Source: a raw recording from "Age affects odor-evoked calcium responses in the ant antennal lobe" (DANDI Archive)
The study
The authors use volumetric two-photon calcium imaging of the antennal lobe in living clonal raider ants (Ooceraea biroi) to ask whether odour coding differs between young, nurse-like workers (about two weeks old) and older, forager-like workers (about two months old). Ants received one of five general odorants, two alarm pheromones or paraffin oil solvent; odours were at 3% or 48%.

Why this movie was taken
It is one recording of many, not chosen for what it shows: a 61-day-old worker given 48% isopropanol, a general odorant, triggered from 2.4 to 7.4 s. GCaMP6s in Orco-positive olfactory sensory axons in the glomeruli reports calcium. Right antennal lobe; up is lateral, right anterior, though the picture may be rotated or mirrored. Top row: mean of 4 planes 25-70 µm deep; bottom row: mean of 4 planes 85-130 µm deep; glomeruli outside these planes are missed. Left: fluorescence, contrast set separately for each row. Right: dF/F against the first 3 volumes (dark grey no change, brighter a rise, black a fall). 40 volumes, 1.21 s apart, 0-47.18 s; 0.385 µm per pixel. Planes were aligned in x and y only: depth shifts can give flicker or bright and dark mottling, and bleaching slow dimming.

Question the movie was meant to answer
Does calcium in the glomeruli change around the isopropanol stimulus, and if so where, when and for how long?

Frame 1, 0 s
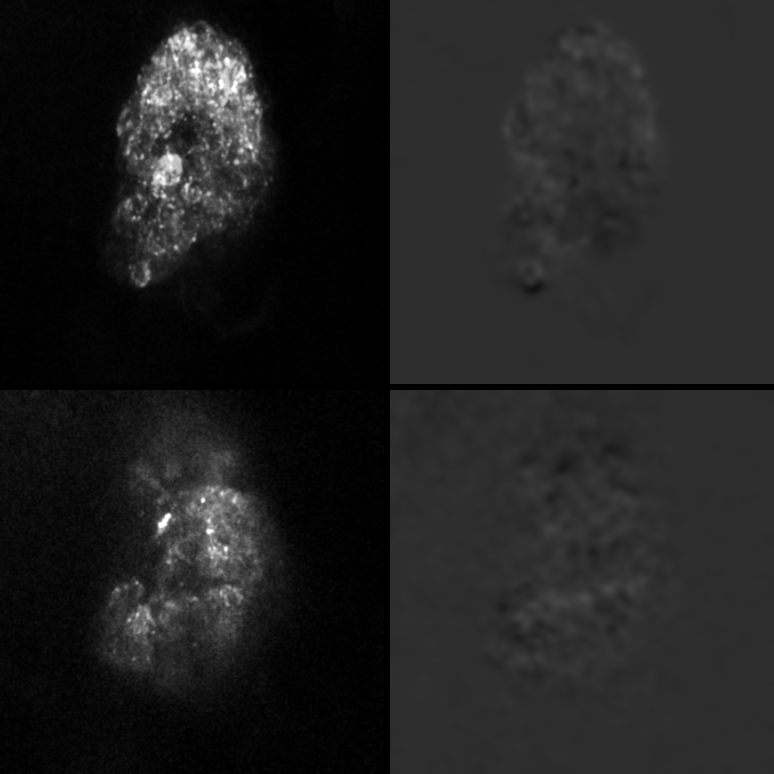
The ant's antennal lobe is at rest, before the odour. Each olfactory sensory neuron in the antenna sends an axon to one glomerulus, generally shared by neurons expressing the same receptor, where it synapses onto projection and local neurons. Odorant receptors pair with Orco to form odour-gated cation channels; when these open, the neurons spike, calcium enters their terminals, and GCaMP6s brightens. The signal therefore reports sensory input to the lobe, not its output. Clonal raider ants have about 500 glomeruli, and the experiment asks which of those sampled here isopropanol recruits in an old, forager-age worker.

GCaMP6s outlines densely packed terminals in the shallow planes, with one compact, bright glomerulus beside a dim central area. The deeper terminals look fainter and blurrier, probably through light scatter. Resting brightness mixes indicator level, axon density and basal calcium, so the bright glomerulus is not necessarily more active.

No glomerulus stands out in dF/F, although this volume belongs to its own baseline and should lie near zero. The adjoining light and dark patches at the lobe's narrow tip suggest slight tissue movement rather than a calcium change. A response should instead fill a whole glomerulus and persist over successive volumes.

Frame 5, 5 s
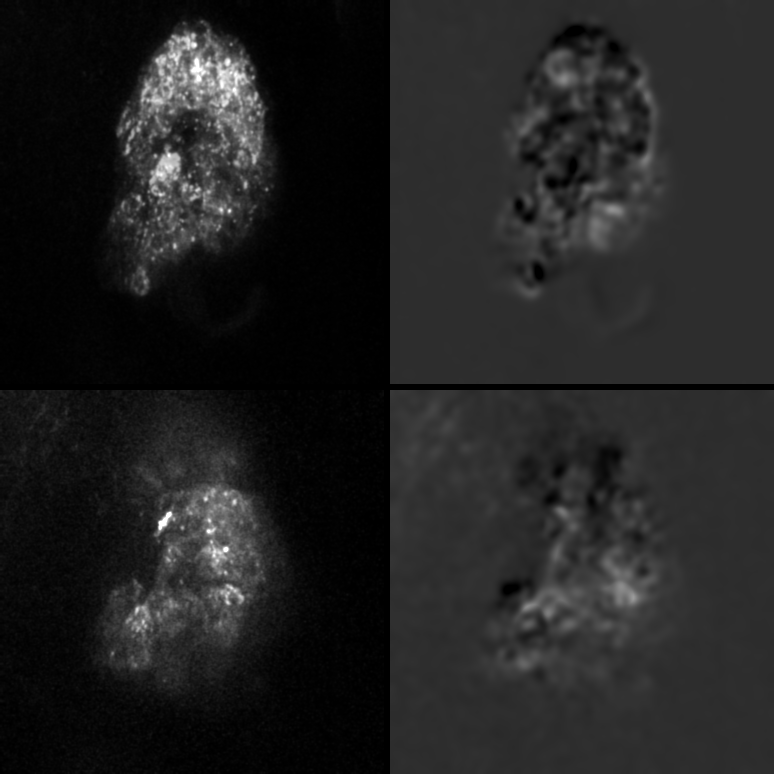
The brain is shifting in depth during the odour pulse just as the first glomerulus begins to brighten, so sensory input evoked by isopropanol cannot yet be read cleanly. dF/F stays nearly flat until about 2 s. Mixed rises and falls then appear at 4 s, mainly in the deep planes, and spread through both depths by 5 s. The resting anatomy changes too: the compact glomerulus shows a different outline, and a faint curved structure beside the lobe becomes clearer, as if the planes now cut through different tissue. The ant probably moved in response to the odour or airflow, or muscle or gut activity displaced the brain.

A round glomerulus near the shallow lobe's lateral, posterior edge shows no rise at 4 s but about 19% by 5 s, roughly 2.5 s after the odour trigger. Its glomerular shape makes it the most specific candidate for receptor-driven calcium entry. Two broader rises, at the shallow lobe's anteromedial margin and in the anterior deep terminals, are larger but follow no clear glomerular outline, and motion could equally bring brighter terminals into these planes. The dark patches are therefore weak evidence for inhibition. Calcium input should persist in whole glomeruli once the tissue settles, then decay after odour offset.

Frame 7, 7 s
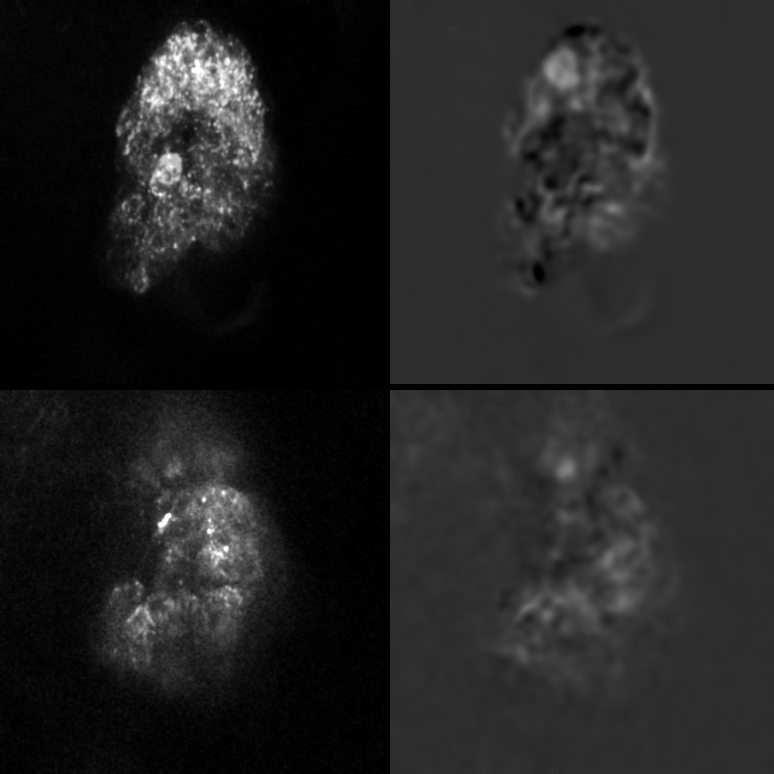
One round glomerulus near the shallow lobe's lateral, posterior edge is now the clearest candidate for isopropanol input. Its dF/F climbs from about 19% at 5 s to 43% at 7 s and fills the whole glomerulus, about 13 µm across, while the mottling around it weakens. This fits sensory neurons sharing a receptor that fire throughout the pulse, with calcium building up in their terminals and GCaMP6s, a slow indicator, integrating it. A spot of nearly equal strength appears directly beneath in the deep planes by 7 s, perhaps the same glomerulus's lower part or its scattered light.

The brain settles partway toward its starting depth, more in the deep planes than in the shallow ones: the compact glomerulus looks rounder again and the deep dark patches largely fade, so they were probably not inhibition. The anteromedial rise weakens although odour is still on, which favours motion there. The anterior deep terminals behave differently. Their sharpest medial patch fades, but a broad rise of about 20% remains with the deep anatomy almost back in place, so part of it is probably a weak, widespread calcium response. Decay after offset will test both candidates.

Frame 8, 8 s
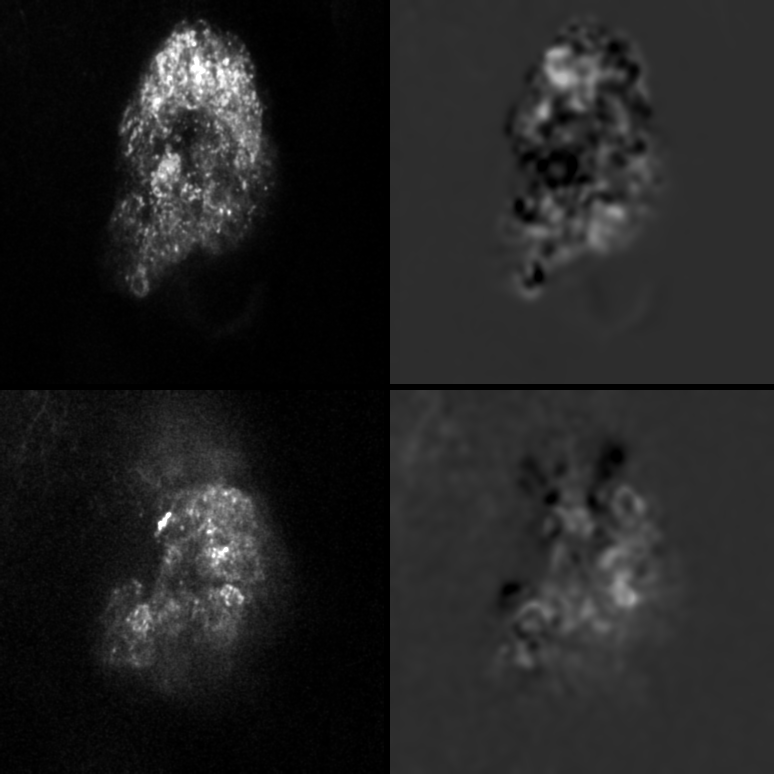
The brain shifts in depth again just after odour offset, so the settling noted at 7 s was only temporary. The compact glomerulus loses its sharp rim and turns dark in dF/F, while ring-shaped glomeruli sharpen in the deep planes, as expected if the planes now sample different tissue. Its darkening is thus poor evidence that its axons were inhibited.

The candidate lateral glomerulus stays bright about 1 s after the pulse should have ended, though less evenly and with brighter patches beside it. Calcium lingering in terminals, odour clearing slowly from the antenna and GCaMP6s's slow decay could all sustain it, but motion now blurs the comparison. The spot beneath it has vanished, probably because that tissue left the deep planes; such a fast loss does not look like calcium decay alone.

The anteromedial rise strengthens again as the tissue moves, further favouring motion over isopropanol input there. The anterior deep rise grows too, so motion adds to it, but it was already present when the deep planes were nearly aligned and probably still includes some calcium.

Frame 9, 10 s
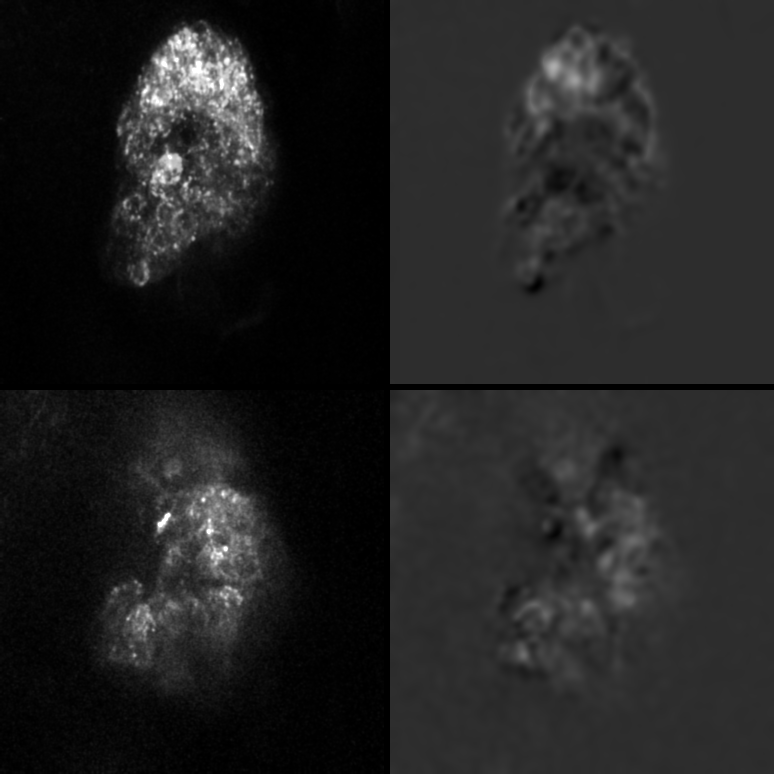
The brain settles back toward its starting depth about 2 s after odour offset, and the lateral isopropanol candidate keeps almost all of its rise, about 41% against 45% one volume earlier. The compact glomerulus regains its round, sharp outline and most of its dark dF/F patch lifts, which supports tissue movement rather than inhibition of its axons. The anteromedial rise disappears almost completely in one volume as the anatomy recovers, making it a poor candidate for isopropanol input.

The lateral glomerulus now merges with raised patches beside it, so weaker neighbouring glomeruli may also be receiving input. A faint, round rise returns in the deep planes beneath it, so its loss at 8 s was indeed mainly displacement. Persistence through this realignment strongly favours real calcium in these terminals. Odour lingering on the antenna, slow calcium clearance or GCaMP6s unbinding could hold it up after the pulse.

The anterior deep terminals also stay raised by nearly 20% with the tissue close to its starting position, unlike the anteromedial margin. Displacement alone explains this less well than a weak, broad response. Remaining light and dark edges, including at the lobe's tip, show that realignment is incomplete.

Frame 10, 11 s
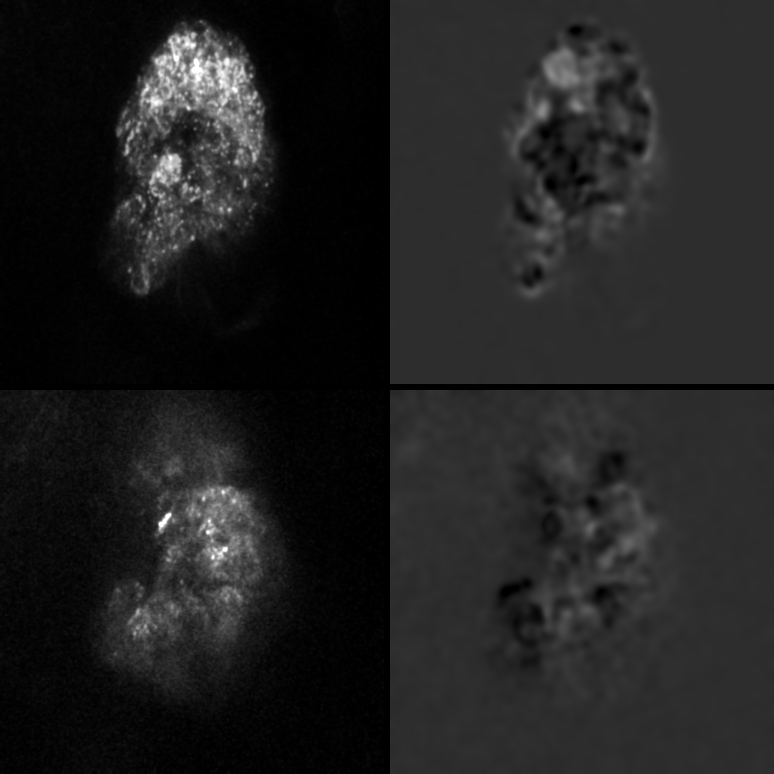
The brain shifts in depth again, yet the lateral isopropanol candidate keeps its raised calcium, about 38%, some 3.5 s after odour offset. Its patchy neighbours have faded, leaving one evenly raised, round glomerulus. That whole-glomerulus pattern, seen in different tissue alignments since 7 s, strengthens the case for calcium in axons sharing a receptor. Residual odour on the antenna, slow calcium clearance or GCaMP6s kinetics could each prolong it.

Elsewhere, dF/F falls abruptly across the shallow centre and in the posteromedial deep glomeruli, which were mildly raised one volume earlier. The compact glomerulus elongates, the lobe's tip extends and the deep ring outlines blur, so movement probably explains most of this. Local GABAergic inhibition of sensory terminals, known in other insects, cannot be excluded. The anterior deep rise weakens to less than half and breaks up. Calcium clearing after a weak response would do this, but so would the shift, so the two cannot be separated in this volume.

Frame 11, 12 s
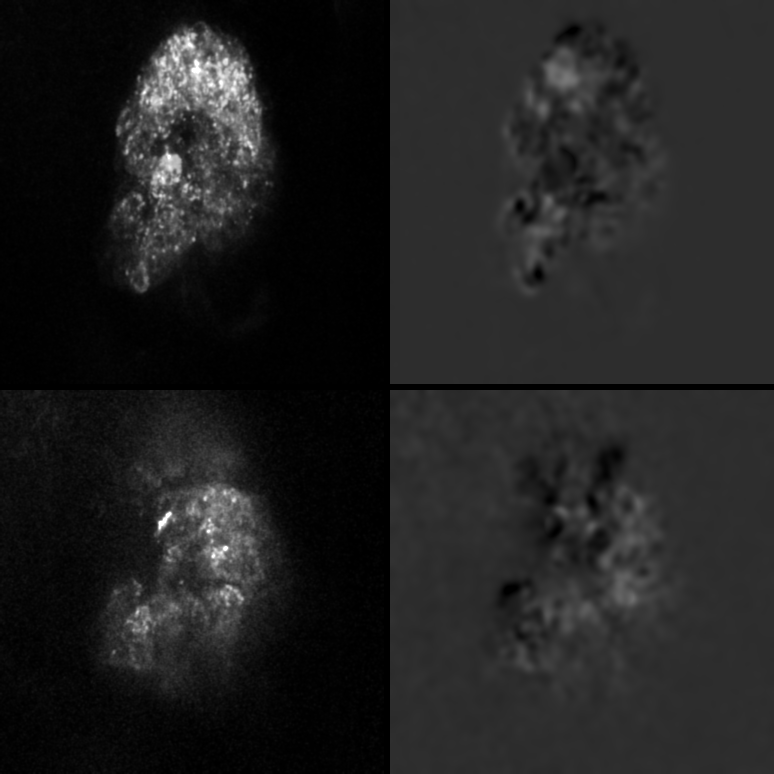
The lateral isopropanol candidate still holds raised calcium about 4.7 s after odour offset, but its signal drops from about 38% to 24% in one volume and is less sharply bounded. Calcium clearance from these terminals and slow GCaMP6s unbinding would produce such a decline. The brain also moved over this interval, however, so one dimmer volume cannot set a decay rate. The faint deep rise beneath the glomerulus gives way to dark patches, as it did during the 8 s shift, which suggests displacement there.

The dark area across the shallow centre largely lifts within one volume as the compact glomerulus becomes rounder again. This coupling weakens the inhibition considered at 11 s and favours movement. The posteromedial deep glomeruli also recover partly, leaving a dark rim.

The anterior deep terminals brighten again, most at their medial end. Because this follows another change in tissue position, it is probably displacement and not new input, even though the steadier rise seen there at 7 and 10 s may have included calcium.

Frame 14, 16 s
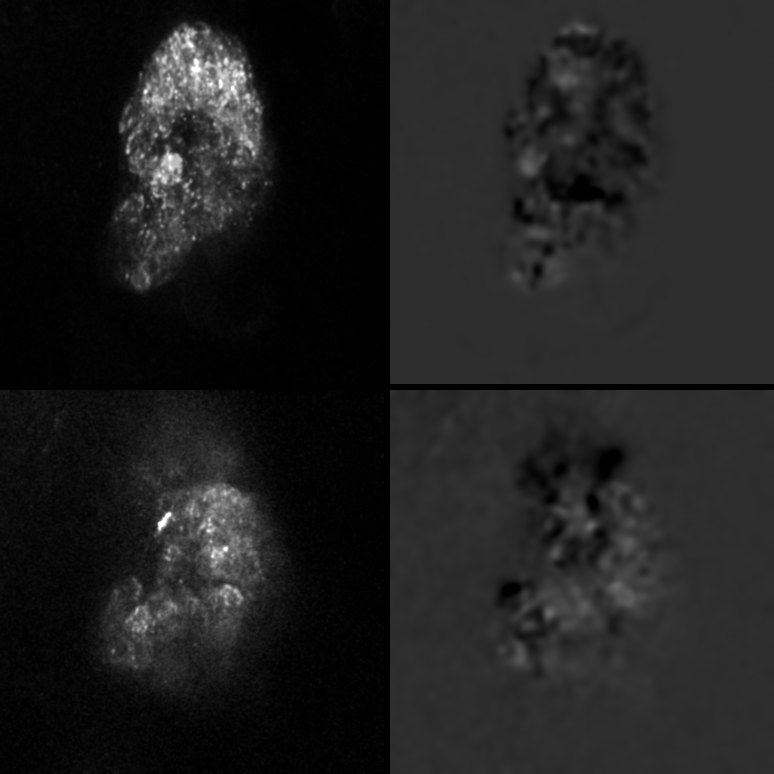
The lateral isopropanol candidate is losing its calcium signal: it stays raised by about 24% at 13 s, falls to about 9% by 15 s, and by 16 s, about 8 s after odour offset, only a weak, patchy rise remains. Once receptor-driven input stops, its terminals should pump out calcium and GCaMP6s should release what it bound, so this fade fits a real response. The shallow tissue around it also darkens by 15 s, however, so movement or a general dimming probably exaggerates the loss.

A dark area anterior to the compact glomerulus deepens to 16 s, which is probably displacement beside a bright structure. On its posterior side, a small neighbouring glomerulus brightens more gradually, to just over 10% from 13 s, becoming conspicuous at 16 s. Local displacement could contribute, but a slow rise through different alignments also fits calcium entering its axons after the odour has ended. Bright rims around the lobe at 13 and 15 s vanish by 16 s, showing continued movement.

The anterior deep terminals stay only weakly and unevenly raised. Dark deep patches persist beside them, so a lasting depth offset explains this remainder at least as well as late calcium.

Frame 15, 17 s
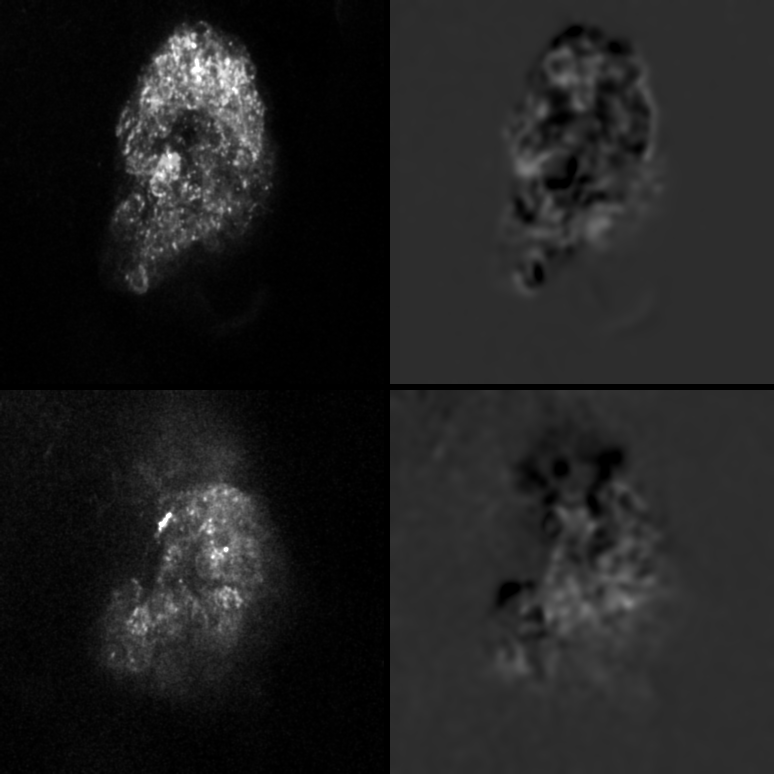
A small glomerulus against the posterior side of the compact glomerulus brightens sharply about 9.5 s after odour offset, its dF/F rising from about 13% to 31% in one volume. It fills as a bounded patch roughly 8 µm across while the tissue around it keeps its pattern. Late or spontaneous firing of its sensory axons could raise calcium this way, but locally displaced tissue remains possible, and the long delay makes a direct isopropanol response doubtful.

The brain also shifts in depth again, and most of the other dF/F changes follow the tissue. The anteromedial rise returns in one volume while the compact glomerulus elongates and its dark flank changes shape, and the curved structure beside the lobe reappears. The same pairing occurred at 5 and 8 s, so these terminals probably brighten because different tissue enters the planes.

The lateral candidate remains weakly raised, but as an uneven, partly ring-shaped patch with dark surroundings, and a round dark spot now lies beneath it in the deep planes. Some residual calcium is possible, but the slight brightening since 16 s is no evidence of renewed firing.

The central and anterior deep terminals also brighten together, while the lateral dark patches persist. This broad change crosses glomerular borders, again favouring displacement.

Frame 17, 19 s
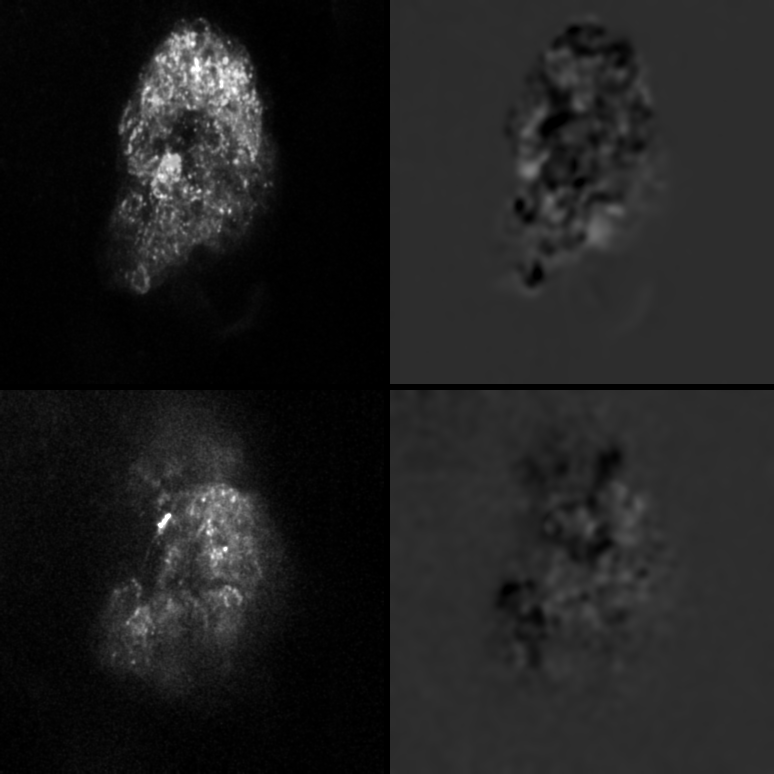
The deep antennal lobe moves back toward its starting depth between 18 and 19 s, and its broad dF/F rise collapses with the movement. The central and anterior terminals change little until 18 s, then lose most of their rise in one volume. The dark patches at the lateral end, including the round spot beneath the candidate glomerulus, lift at the same time as faint tissue reappears there. Calcium clearance would remove rises but not restore neighbouring falls, so displacement explains this better than ending sensory input or inhibition.

The lateral isopropanol candidate is now only faintly raised, about 11 s after odour offset. Its ring-like patch dims while the tissue realigns, so its response has probably largely ended, though its decay still cannot be timed.

The anteromedial terminals stay bright and become more compact as the dark flank beside the compact glomerulus shrinks. This persistence slightly weakens the motion-only reading, but the curved structure beside the lobe remains visible, so the shallow tissue is still displaced, and a late response is unproven.

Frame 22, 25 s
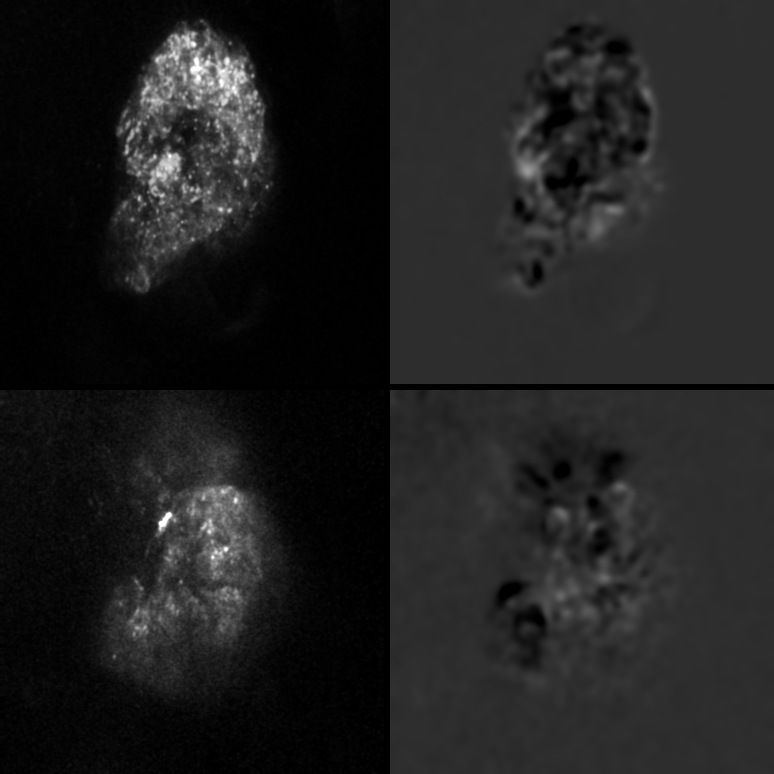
The deep antennal lobe leaves its starting depth again by 21 s, so the realignment at 19 s was brief and still hides any late calcium. The anteromedial deep terminals brighten from 21 to 24 s, about 14-17 s after odour offset, then break into fine light and dark mottling by 25 s. This rise spans several glomeruli and comes with the returning round dark spot beneath the lateral candidate. As it collapses, the ring-shaped deep glomeruli blur and the posteromedial dark patches sharpen into crescents, which favours displaced tissue over delayed sensory input.

The lateral isopropanol candidate keeps only a faint, partial ring, with no sustained recovery. Its axons have probably largely stopped responding, but this residue could be either slow calcium clearance or misaligned tissue.

The small glomerulus on the posterior flank of the compact one stays bright in every volume, varying between about 20 and 40%, while the shallow anteromedial rise weakens at 22 s, returns, then becomes patchy. Holding on through these shifts makes the flank signal harder to explain by depth alone; late or spontaneous calcium there is plausible, though local tissue deformation is not excluded. The compact glomerulus itself looks broader and less sharply bounded by 25 s, with dark tissue beside it.

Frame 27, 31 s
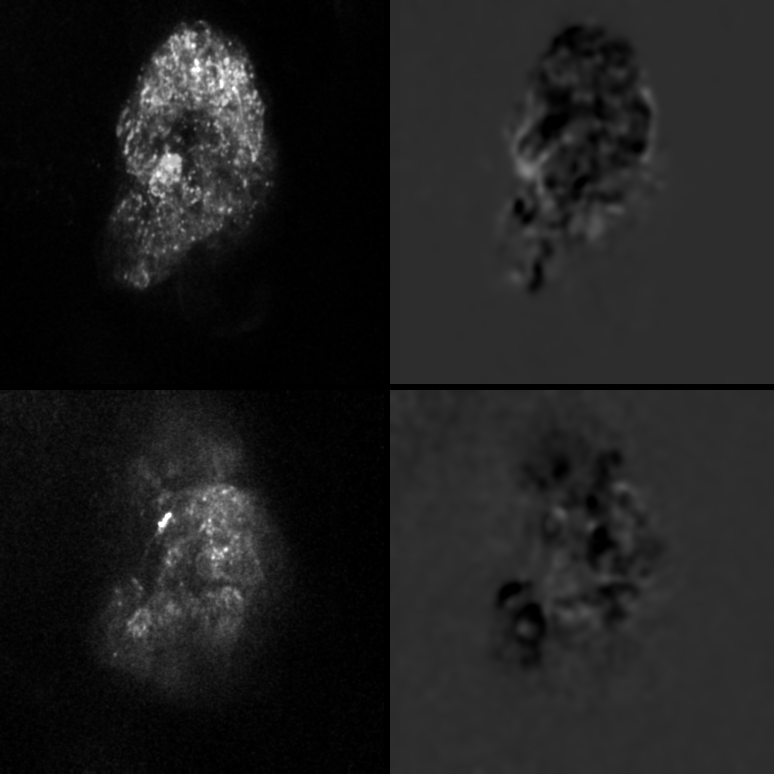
The deep antennal lobe keeps shifting in depth, and its sensory terminals show no steady late response to isopropanol. A broad anteromedial rise strengthens at 27 and 29 s, weakens at 28 and 30 s, and mostly breaks into dark patches by 31 s. The posteromedial dark crescents partly lift at the two peaks and deepen again afterward. GCaMP6s decays too slowly to explain such volume-to-volume reversals across many glomeruli, so recurrent movement, perhaps from muscle or gut, is more likely.

In the shallow lobe, by contrast, the small glomerulus on the compact glomerulus's posterior flank holds a steady rise of about 35% in all these volumes. A signal this stable while its surroundings fluctuate probably reflects sustained calcium in its axons, or tissue that has been locally displaced for good. Its cause is unknown.

The lateral candidate keeps a faint ring until 30 s, then sinks into the dark surroundings by 31 s, about 24 s after odour offset. Its response has probably ended, although displacement still hides when.

The compact glomerulus regains a rounder outline at 31 s as the shallow anteromedial rise and the curved structure beside the lobe fade together, again tying that rise to tissue position. Shallow darkening nevertheless persists across many glomeruli; bleaching may add to residual displacement, and inhibition remains unproven.

